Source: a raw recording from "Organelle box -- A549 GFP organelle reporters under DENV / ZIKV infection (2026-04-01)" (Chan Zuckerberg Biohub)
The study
Live A549 human lung adenocarcinoma cells, each well carrying one GFP-tagged organelle marker, were imaged in 3D every 6 h on a spinning-disk confocal, either uninfected or infected with Dengue or Zika virus, with two replicate wells each. The collection allows organelles and cell state to be compared across these conditions.

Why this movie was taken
It is one of 17 Zika fields with the SEC61B (endoplasmic reticulum) marker, from well A5; nobody chose it for what it shows. The left panel is reserved for GFP-SEC61B, but GFP was not recorded in any of the four frames, so it is black and says nothing about the reticulum. The right panel is one plane of label-free phase, reconstructed from brightfield. Scale 0.352 µm per pixel; frames at 0, 6, 12 and 18 h after the first. Filming began a few hours after virus was added; the exact delay and dose are not given. No channel reports which cells are infected. Cells can move, divide or detach unseen between frames. No drift or focus correction was added; machine-predicted nucleus and membrane channels are not shown.

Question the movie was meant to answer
In a Zika-infected well, do the number, shape, arrangement or phase texture of the cells change over 18 h, and if so, how?

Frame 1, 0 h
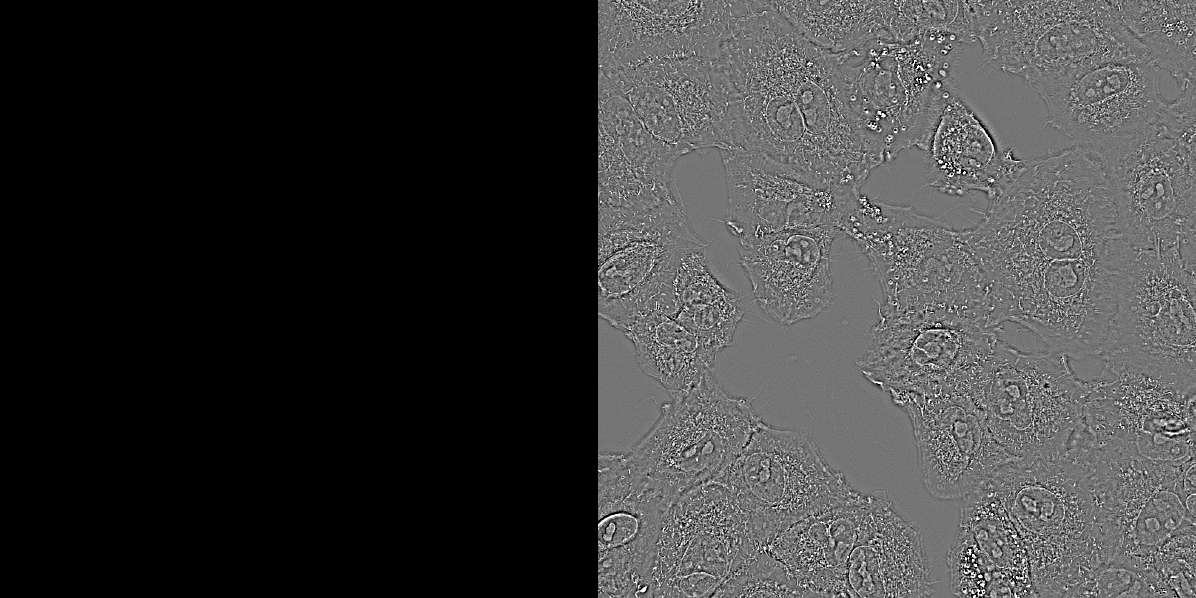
These A549 cells, a lung epithelial cancer line, grow as a flat, adherent sheet, gripping the substrate and their neighbours. Zika virus enters such cells by endocytosis. From other work, its RNA is translated at the endoplasmic reticulum and copied in pockets of that membrane, which by 24 h cluster on one side of the nucleus in most infected A549 cells [PMC13288479]. Vacuolation and death follow in some cell types, but unmodified A549 sheets infected at low dose kept their cover for six days [PMC7349056], so an intact sheet would not mean absence of infection. With no SEC61B signal, the movie can test only visible consequences: cell loss, rounding, retraction or altered texture.

Only hours after virus was added, most cells look attached and intact. They are thinly spread, with smooth nuclear outlines, distinct nucleoli and fine granules and short threads, probably mitochondria and vesicles, concentrated around the nucleus. The sheet is not confluent: about 13% of the field is open, bordered by thin lamellae and fine filopodia or retraction fibres. Several cells seem to hold two abutting nuclei, suggesting failed cytokinesis or fusion, although closely apposed daughters are possible.

The population already varies. One compact, thicker cell beside a gap has a strongly refractile edge, and a few cells carry clusters of large round bodies, probably lipid droplets or endolysosomes. Refractile and vesicle-laden cells also occur in uninfected wells of this experiment, so none of these features identifies an infected cell.

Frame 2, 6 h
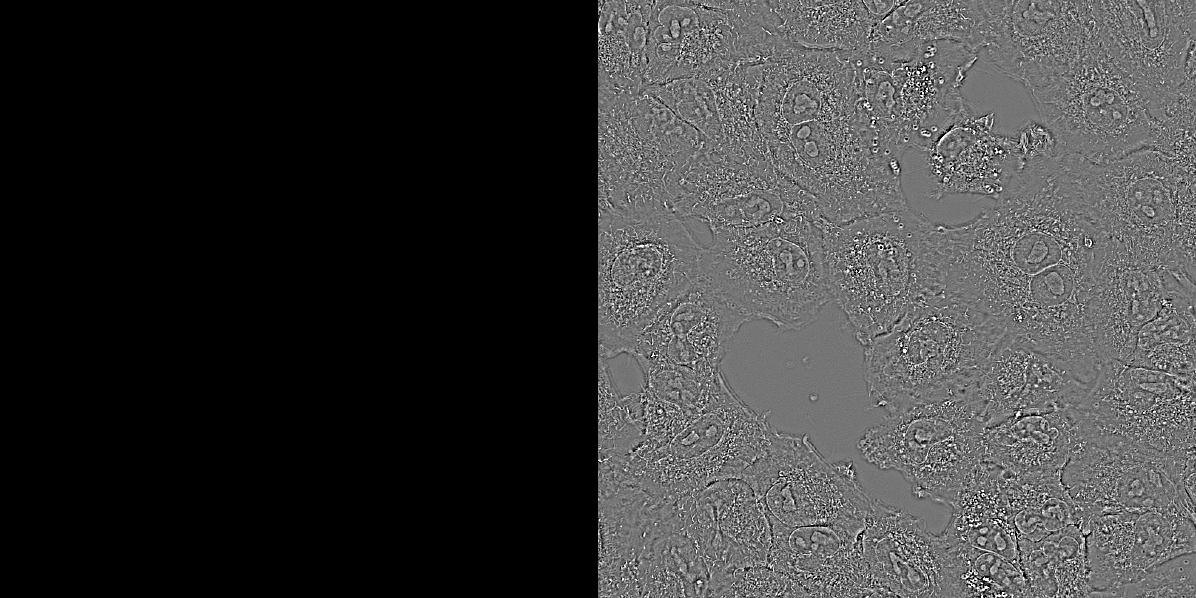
The A549 sheet is still spreading rather than collapsing. Cells on facing margins have advanced and made contact, so open space has fallen from about 13% to 6% of the field and the arms of the largest gap are nearly sealed. Lamellipodial migration and spreading probably drive this, with division possibly contributing, since nuclei look more crowded toward the lower right; six-hour gaps hide any mitosis. Widespread virus-induced detachment is not evident.

The two large cells with abutting nuclei keep their pairs, which favours stable binucleation over daughters about to separate. In the upper-left one the pair has swung round, so the nuclei turn together inside the cell.

The compact refractile cell has changed most. It keeps a bright rim around part of its nucleus, but elsewhere it has spread into a coarsely granular, ragged-edged shape and extends a stalk ending in a ruffled tuft across the gap. Similar tufts tip protrusions of uninfected cells in this experiment, so the cell is more likely ruffling and spreading than degenerating, though blebbing cannot be excluded. Its neighbour still carries large round bodies.

Some nuclei now look lobed or indented, a few beside dense granular cytoplasm. Perinuclear replication membranes might press on nuclei, but crowding or abnormal division could do the same, and uninfected wells also contain lobed and clustered nuclei, so infection remains unproven.

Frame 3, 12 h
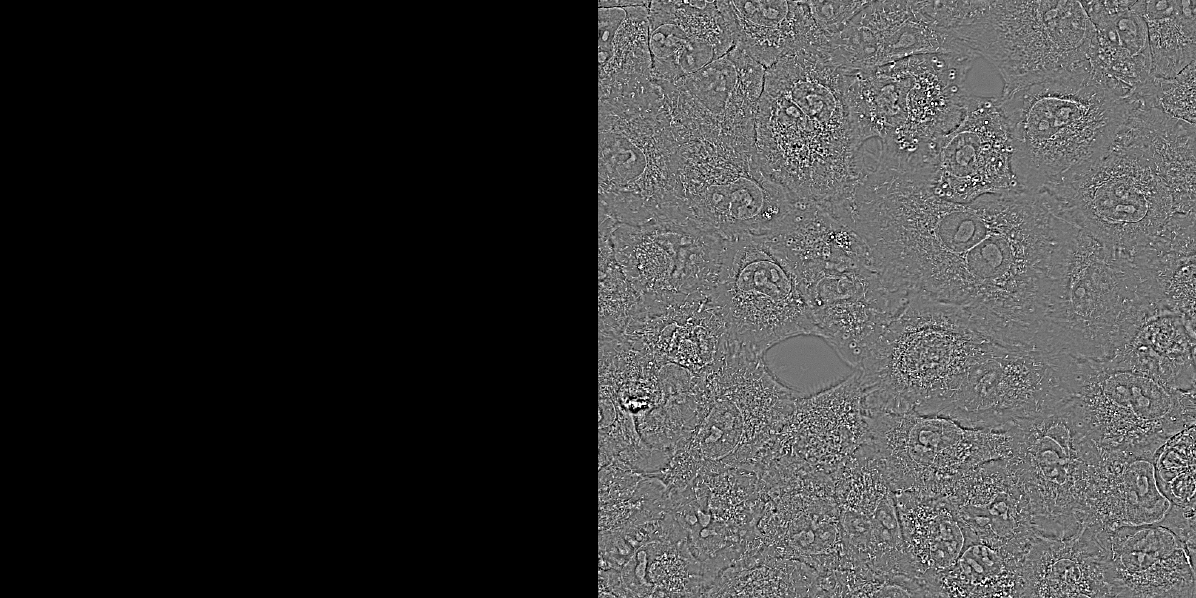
The A549 sheet has nearly closed: only about 1% of the field remains open. Cells have advanced into both openings, leaving one oval about 32 by 22 µm and a remnant beside the droplet-rich cell. The oval's whole margin is now smooth and concave, whereas at 6 h that gap mixed smooth stretches with ragged ones. In other epithelia, concave edges favour contraction of an actin purse string and convex edges favour crawling [PMC12527913], so a shared cable probably helps here alongside lamellar spreading. An uninfected field of this experiment narrows to similar smooth-edged gaps at the same time.

The compact refractile cell has flattened against its neighbours and shows an intact nucleus and nucleoli. It still carries large round bodies, but the ruffled tuft beside it is gone, as expected if the cell had been spreading.

Both binucleate cells persist. In the upper-left one, the nuclear pair has turned again and coarse, high-contrast granules now crowd one side of it, probably by organelle transport toward the centrosome. Zika replication membranes gather on one side of the nucleus in A549 cells [PMC13288479], but unlabelled granules cannot be identified as such, and stress or repositioning of the centrosome could do this.

A sharply bordered cell at the right edge encloses rounded, rimmed bodies, perhaps lobes of a nucleus, vacuoles or an engulfed cell. A dense refractile body at the left is probably a dying cell or its remains. Widespread cell loss is still absent.

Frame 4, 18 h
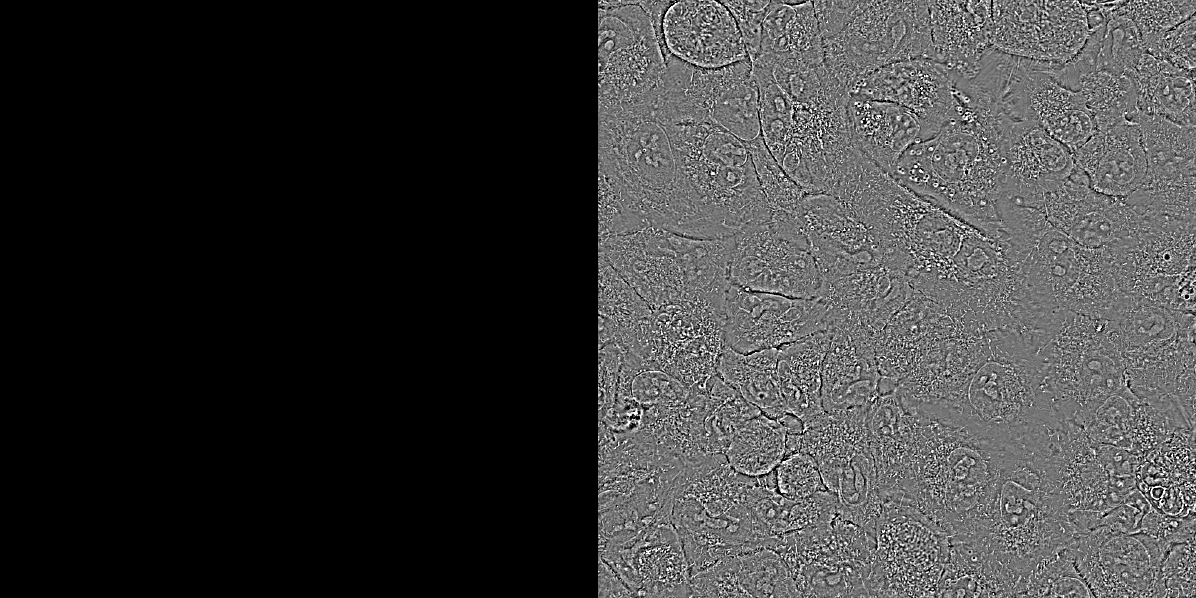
The A549 sheet has closed completely, and cells with nuclei now occupy the oval's site. Migration and spreading probably sealed it, perhaps helped by division. The gap beside the droplet-rich cell is now covered by a thin lamella with fine parallel fibres, probably actin bundles. Where one droplet-rich cell was apparent at 12 h, two droplet-bearing cells lie against each other across a sharp border. This is the movie's best candidate for a division, although a neighbour carrying droplets could have moved in. Many borders are sharper, suggesting that cells are becoming thicker, more crowded or retracting slightly from one another; an uninfected field that closes over the same hours also gains sharp borders.

Several cells have newly rounded into compact, granular forms with refractile rims: two at the top margin and an adjacent, unequal pair below the closed oval. One at the top, about 30 µm across, has coarse material in its middle and no nuclear outline. Mitotic rounding would give this, and an uninfected well contains rounded cells of the same size and look, but without a clear chromosome plate stress rounding remains possible.

The central binucleate cell keeps both nuclei but has drawn up along one long, straight edge. The upper-left one is probably still in place, since the same coarse granules lie beside at least two nuclear outlines.

The dense body at left and the right-edge cell apparently persist, the latter with a conspicuous ring about 4–5 µm across beside its other rounded bodies, so local degeneration is plausible. Widespread loss is still absent. None of this can be assigned to Zika.

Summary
A549 cells adhere to the substrate and each other, and extend lamellae into free space until they meet. Zika virus replicates on their ER, but neither virus nor ER is visible here, so the movie shows only cell behaviour. Open space fell from about 13% of the field at 0 h to 6% at 6 h, 1% at 12 h and none at 18 h, when nucleated cells occupied the last oval gap and a fibrous lamella covered the remnant beside it. Migration and spreading probably drove closure, perhaps with a contractile cable around the smooth-edged oval. Nuclei also became more crowded, roughly 40 by eye at 0 h and 60 at 18 h, so division or immigration contributed. No mitosis was caught, but two droplet-bearing cells side by side at 18 h, where one was apparent at 12 h, may be daughters. One compact refractile cell sent out a ruffled tuft at 6 h and had flattened against its neighbours by 12 h, which fits spreading better than degeneration. The central binucleate cell kept both nuclei throughout, and the upper-left one probably did too, with coarse granules gathered beside its nuclei from 12 h. At 18 h more cells had sharp borders and several were rounded, while a dense body and a cell containing ring-like bodies suggested local degeneration.

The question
Partly. All four frames show change: cells closed the gaps and crowded together, and no widespread loss reduced the sheet. Cell number appears to rise by about half, but without tracking, division cannot be separated from immigration. Shape changed mainly between 12 and 18 h, from broad, flat cells toward smaller, sharply bordered ones, some of them rounded. Phase texture varied from cell to cell: coarse granules beside one nuclear pair from 12 h, and rounded bodies in one cell at 12 h that included a clear ring at 18 h. Texture contrast across the sheet rose by about a fifth between 12 and 18 h; uncorrected focus or cell thickening could cause that. The movie does not answer whether Zika caused any of this. Infected cells are unmarked, and an uninfected field of the same experiment also closes from about 27% open to none in 18 h, crowds and gains sharp borders, with a smaller rise in texture contrast (about 8%). Multinucleate and rounded cells occur in uninfected wells too. Intact cover does not exclude infection either, because unmodified A549 sheets infected at low dose kept their confluence for six days in other work [PMC7349056].

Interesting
1. The right-edge cell already encloses rounded, rimmed bodies at 12 h and shows a clear ring about 4–5 µm across at 18 h. Zika causes ER-derived vacuolation in some other cells [PMC6971992], but a lobed nucleus, degeneration or one cell engulfing another fits too. Confidence is low. Viral envelope staining with ER, lysosome and membrane markers in 3D would separate these.

2. In the upper-left binucleate cell, coarse granules crowd one side of the nuclei at 12 h and probably still do at 18 h. In A549 cells, Zika replication vesicles cluster on one side of the nucleus, near the centrosome, in about 80% of infected cells by 24 h [PMC13288479]; ordinary organelle gathering could look the same. Confidence is low. Double-stranded RNA staining with SEC61B, pericentrin and tubulin would test it, with uninfected binucleate cells as the control.

3. Large rounded cells without clear nuclear outlines appear at 18 h, along with an adjacent, unequal pair. An uninfected well has rounded cells of the same size, about 30 µm, so mitosis is the simplest reading, but delay in mitosis or rounding under stress is possible. Confidence is low to moderate. Imaging every 5–10 minutes with labelled histone and a caspase reporter, in infected and uninfected wells, would tell.

